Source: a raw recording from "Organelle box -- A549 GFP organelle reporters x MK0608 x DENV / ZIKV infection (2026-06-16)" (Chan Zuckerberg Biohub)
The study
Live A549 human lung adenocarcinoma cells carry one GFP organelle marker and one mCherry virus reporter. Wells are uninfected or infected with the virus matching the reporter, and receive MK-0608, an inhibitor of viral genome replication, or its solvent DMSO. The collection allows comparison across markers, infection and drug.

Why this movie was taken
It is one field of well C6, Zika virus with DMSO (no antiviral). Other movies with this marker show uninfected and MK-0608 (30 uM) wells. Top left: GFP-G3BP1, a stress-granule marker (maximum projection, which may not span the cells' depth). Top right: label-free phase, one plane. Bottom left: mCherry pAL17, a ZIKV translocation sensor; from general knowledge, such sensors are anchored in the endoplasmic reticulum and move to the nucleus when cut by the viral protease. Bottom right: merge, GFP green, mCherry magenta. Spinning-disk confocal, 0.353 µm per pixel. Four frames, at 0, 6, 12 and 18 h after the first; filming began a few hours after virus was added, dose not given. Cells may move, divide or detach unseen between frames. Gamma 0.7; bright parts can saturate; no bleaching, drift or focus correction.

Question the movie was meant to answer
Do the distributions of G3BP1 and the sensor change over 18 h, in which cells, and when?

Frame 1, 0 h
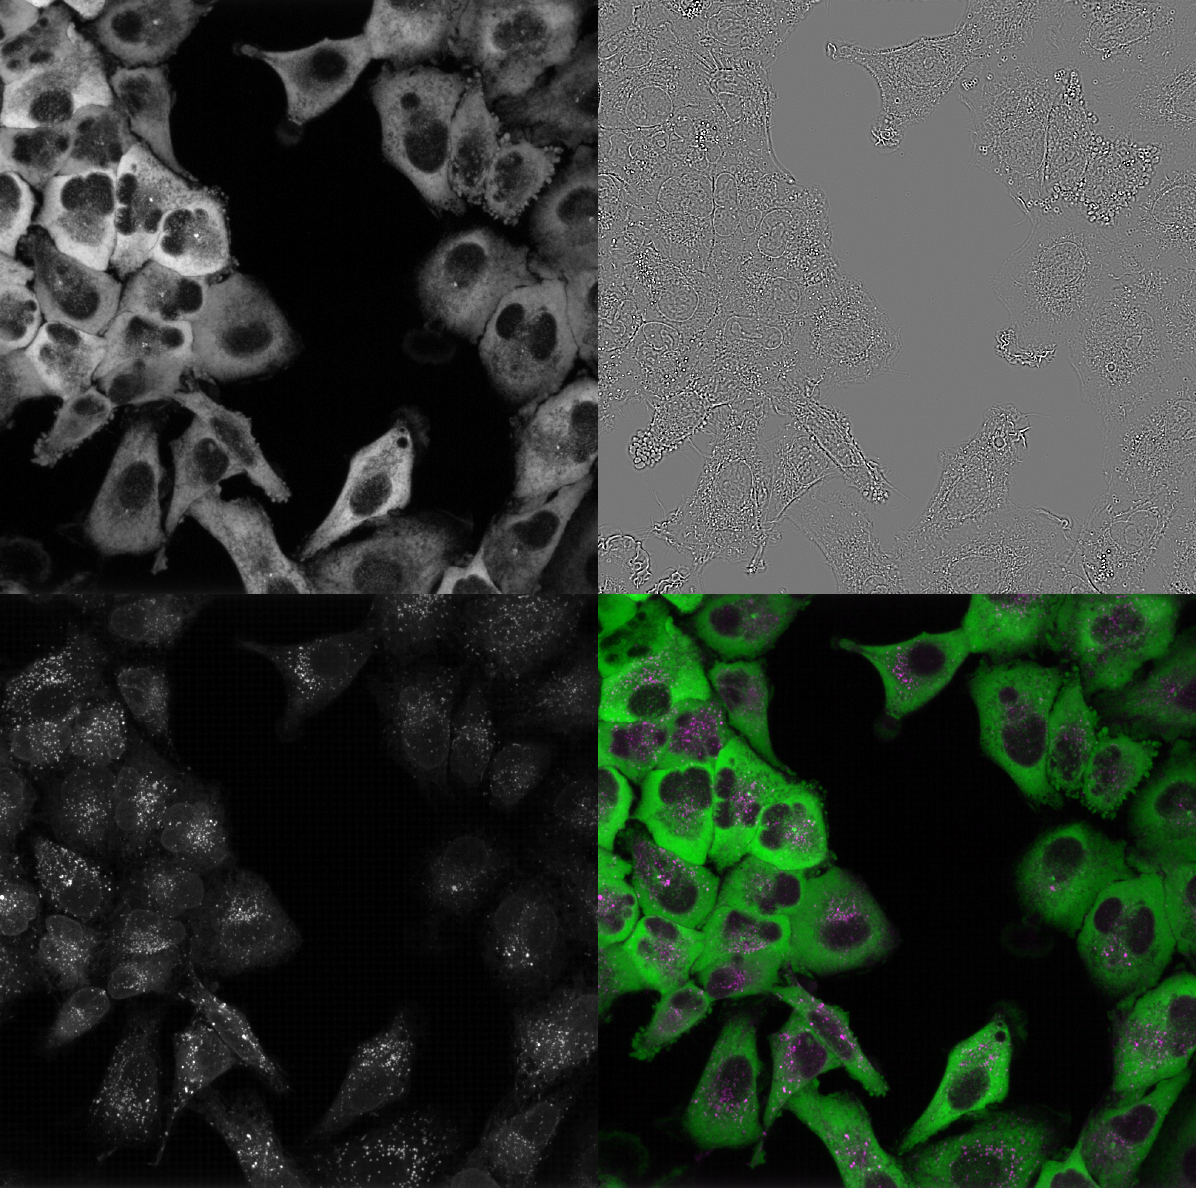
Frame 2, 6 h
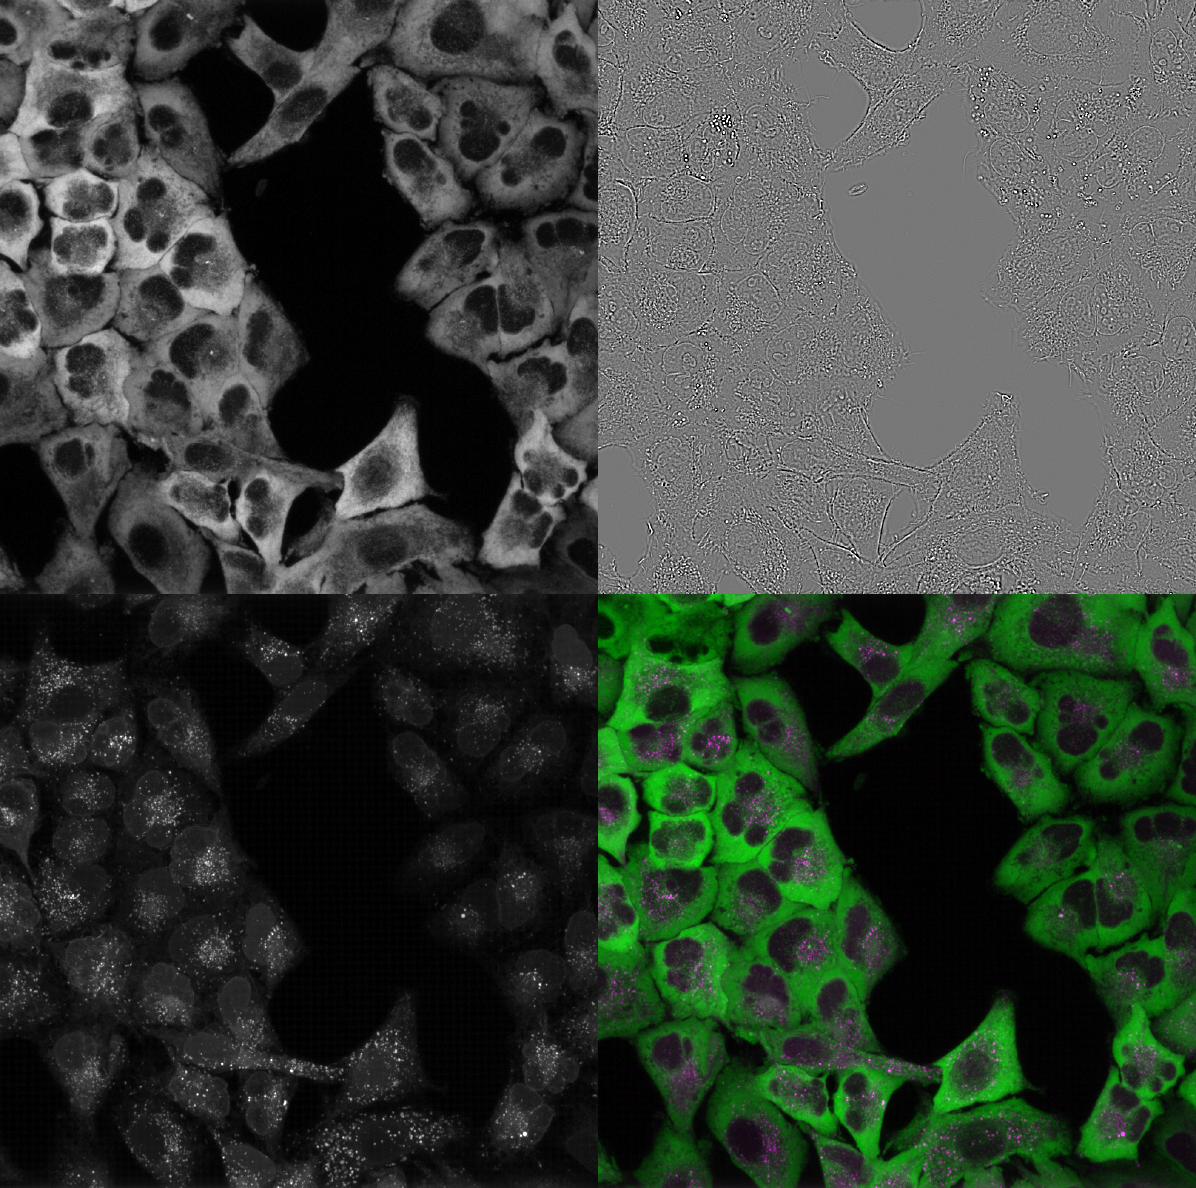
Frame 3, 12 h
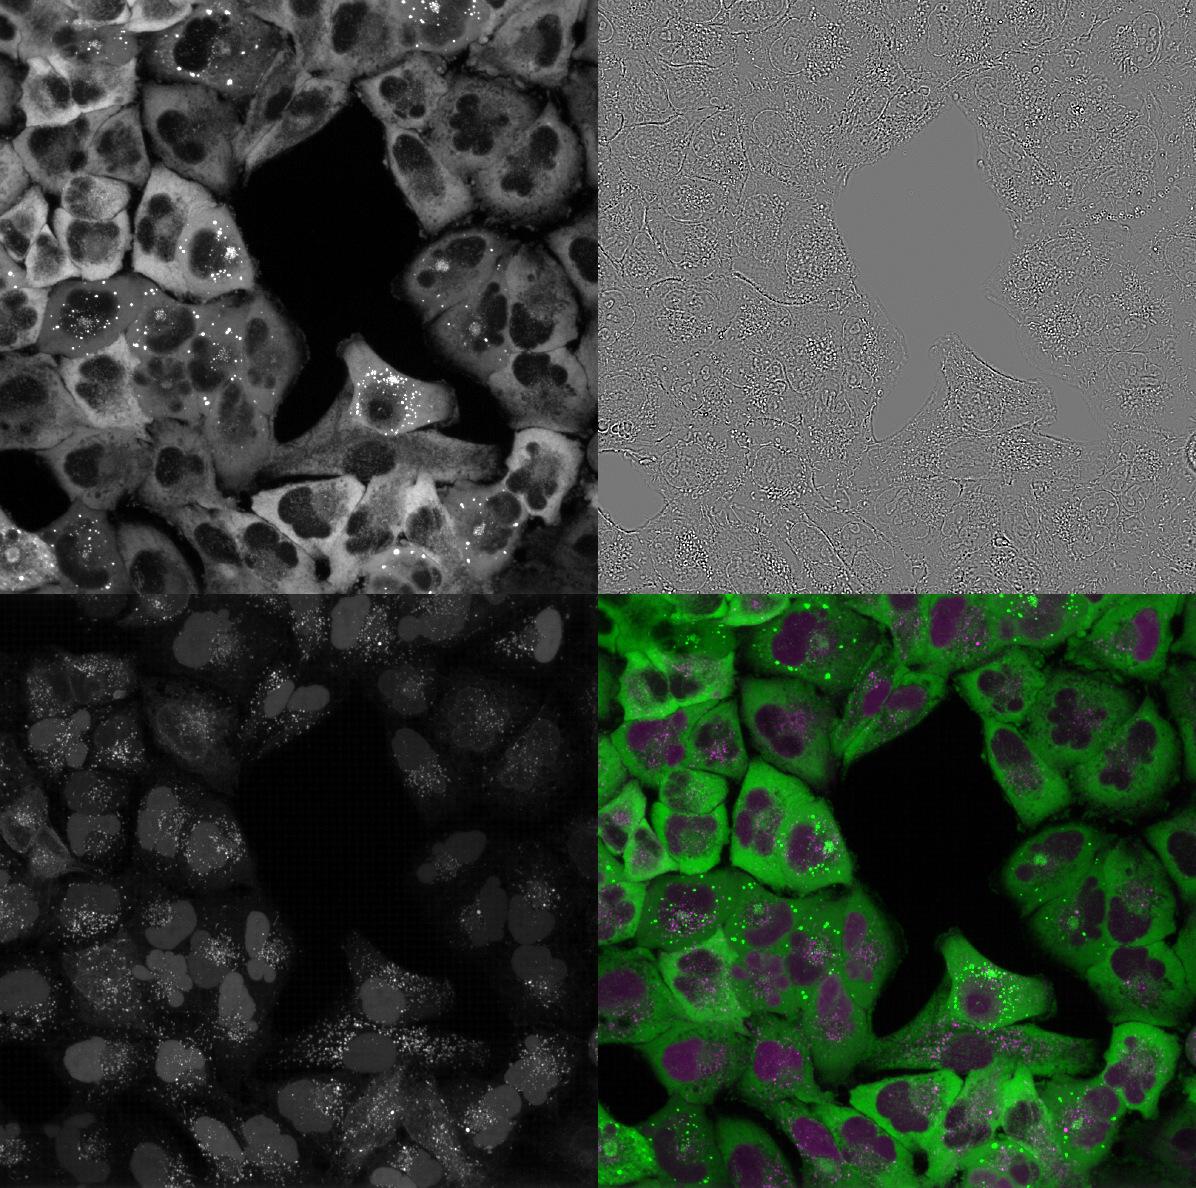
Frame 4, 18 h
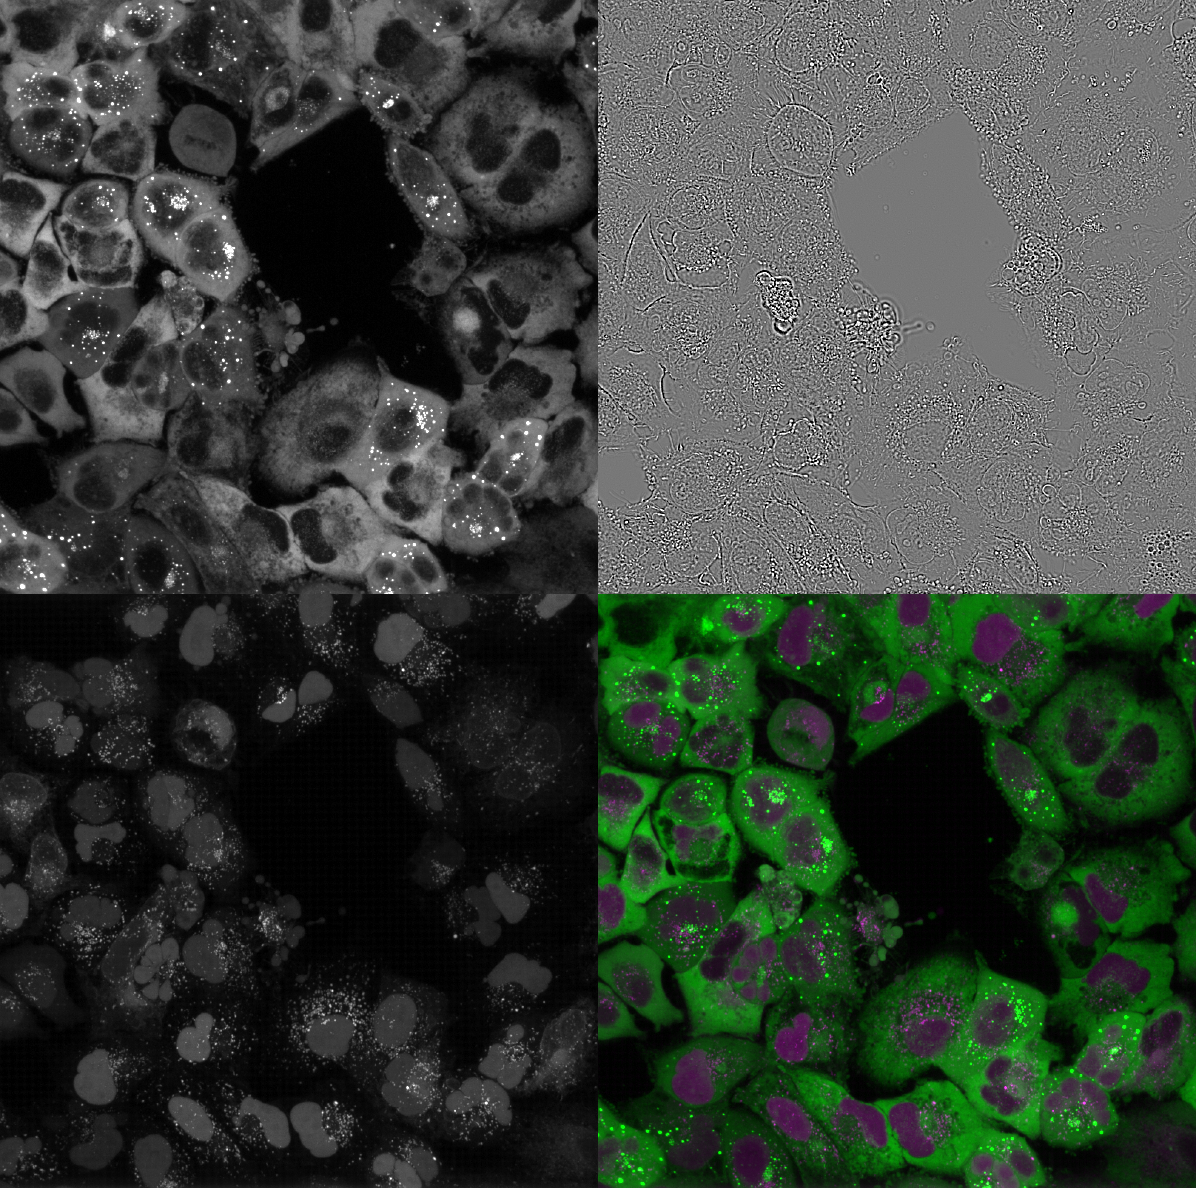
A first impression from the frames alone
Strong protease reporting and G3BP1 condensation separate from cell to cell. Frames: the broad cell's nucleus becomes more than four times as bright as its surroundings by 18 h, yet its G3BP1 stays mostly diffuse, while the adjacent spindle-shaped cell is multifocal at 12 and 18 h. Other filled nuclei also belong to cells with diffuse G3BP1. Inference: cells may split into a state where the virus suppresses condensation and makes much protein, and a state where dsRNA sensing condenses G3BP1 and restricts viral protein. Differences in infection time, sensor amount or G3BP1 amount could give the same pattern.

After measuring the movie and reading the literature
Zika-infected cells form G3BP1 granules unevenly
In one well of Zika-infected lung cells, 29 of 135 nuclei filled with the viral-protease reporter lay in cells without detected G3BP1 granules at 18 h while 87 lay in cells with several, and reporter brightness did not clearly separate the two; the cause was not tested.

The observation is real. At 18 h the broad cell's nucleus is as full of reporter as its neighbour's (0.121 and 0.109), with 0 and 35 G3BP1 foci. Across four fields of one infected well, 29 of 135 filled outlines have no detected focus at 18 h and 87 have at least three; every field has both. In the one uninfected field opened, 3 of 49 outlines pass the focus detector; in one MK-0608 field, 5 of 20 filled outlines have foci.

The interpretation needs tests that these movies cannot supply: viral protein, dsRNA, RNase L or PKR activity, and frames closer than 6 h. Its one prediction testable here, less reporter in cells with foci, was not met: 1.00-fold (CI 0.87-1.13) at 12 h and 1.03-fold (0.86-1.20) at 18 h. Looser focus rules even gave more reporter in foci outlines (p 0.011 and 0.037). The null is not tight: per GFP, a one-third deficit remains possible.

A permanent split is not shown either. The focus-free share fell from 37 of 116 to 29 of 135, and 6 of 17 filled, focus-free outlines tracked by eye gained foci in 6 h. The 11 that did not were no dimmer (p 0.34), so reporter level did not set the lag there. A variable lag fits best; a long fixed delay remains possible.

A host RNA-sensing response is the likely, untested cause. A549 make small G3BP1 bodies when RNase L is active, and about half of dengue-infected A549 do not activate it. Nuclear-to-cytoplasmic G3BP1 is higher in foci outlines (0.43 against 0.25), as predicted, but not significantly by eye scoring at 12 h or in the MK-0608 field, and rounding in a projection could mimic it. Whether the foci are stress granules is open.

One result favours the first reader: reporter grew 1.05-fold in 8 outlines already bearing foci and 1.36-fold in 11 staying diffuse (p 0.005). It is post hoc, from one field, includes a doubtful outline, and could reflect less reporter synthesis.

The projection can hide foci, 6 h sampling hides transient ones, display saturation prevents focus brightness being used, and zones can borrow neighbours' foci. Eye scoring agreed with the detector (37 of 39 positives; 4 of 67 negatives flagged), so these are unlikely to make the whole mixture. GFP amount may contribute: foci outlines are brighter at 18 h under some detectors.

No paper accompanies the record. PMC10830107, nearest, already reports stress granules in only 10% of ZIKV-infected A549, fixed and, by its legend, RNase L-knockout. What remains is a live example, from one well.

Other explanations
1. One fixed delay after filling. For: the broad cell lagged its neighbour at 12 h; 6 of 17 converted; focus-free share falls. Against: 11 of 17 did not convert and were not dimmer (0.106 v 0.098). Time of filling is known only to 6 h, so a delay above about 6-12 h is not excluded. About 15%.
2. Viral suppression in diffuse cells. For: ZIKV blocks arsenite granules in Vero and Huh7 (PMC5531678, PMC6613768). Untested here: no stress challenge. About 20% as a contributor.
3. GFP-G3BP1 or reporter expression. For: at 18 h foci outlines have more GFP under all three detectors (p 0.003, 0.057, 0.027), though the absolute threshold itself favours bright cells. Against: equal GFP at 12 h (p 0.40-0.75) and by eye scoring at 18 h (p 0.58). About 15% as main cause.
4. Measurement: foci outside the projection, neighbours' foci, or larger zones; foci outlines have larger nuclei (1156 v 989 px, p 0.019). This can move counts, but the eye check (37/39, 4/67) makes it under 10% as the whole explanation.

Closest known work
All were opened as passages, not read whole.
Nearest: PMC10830107, ZIKV in A549 at 24 h (Fig. 6A legend: RNase L-knockout): 10% of infected cells with stress granules, nearly all phospho-eIF2alpha positive. By text and caption it shows the same mixture for ZIKV. Differs: fixed, knockout line, no protease reporter.
PMC9651596: about half of DENV2-infected wild-type A549 do not activate RNase L; many form RLBs and move PABPC1 to the nucleus; G3BP1 moves after poly(I:C). Differs: DENV, fixed.
PMC8177694: RNase L-active DENV-infected A549 show only small decreases in viral protein. Same direction as the near-equal reporter; differs: DENV, fixed, RNase L read by GAPDH mRNA.
PMC7008361: live RLBs and stress granules after poly(I:C).
PMC5531678: 0% of unstressed ZIKV-infected Vero cells with granules; arsenite 21.6% v 81.4% in mock.
PMC6613768: ZIKV inhibits arsenite granules; about 20% of infected cells keep them.
PMC9640912: live ER-anchored flavivirus protease reporter moving to the nucleus.
Left as new: only the live pairing of protease reporter and G3BP1 for ZIKV in the same cells; I did not find this in print.

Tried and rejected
Permissive focus threshold flagged 29 of 58 unfilled uninfected outlines; raised to local excess >0.3 and >1.8x background and checked by eye.
Loose 'filled' rule called 23-39 nuclei per uninfected frame filled; tightened (ratio >3, smooth interior), leaving 0-2.
'Foci only in filled cells': dropped as a general claim. All 24 eye-positive outlines were filled at 18 h in the main field, but in the pool 56 of 110 outlines failing the filled rule at 18 h, and 43 of 144 at 12 h, had >=3 foci. Many look like lobed nuclei or sensor puncta, but this was not scored. Clearly unfilled outlines (ratio <1.8) had foci in 0 of 6 in C6, too few to decide.
Nucleus/surround ratio as main measure: lower in foci outlines in the main field (p 0.019), not in the pool (p 0.63), with a near-black denominator.
Checks ended in errors; 26 gave no data, and a check's pooled results were printed before its error.

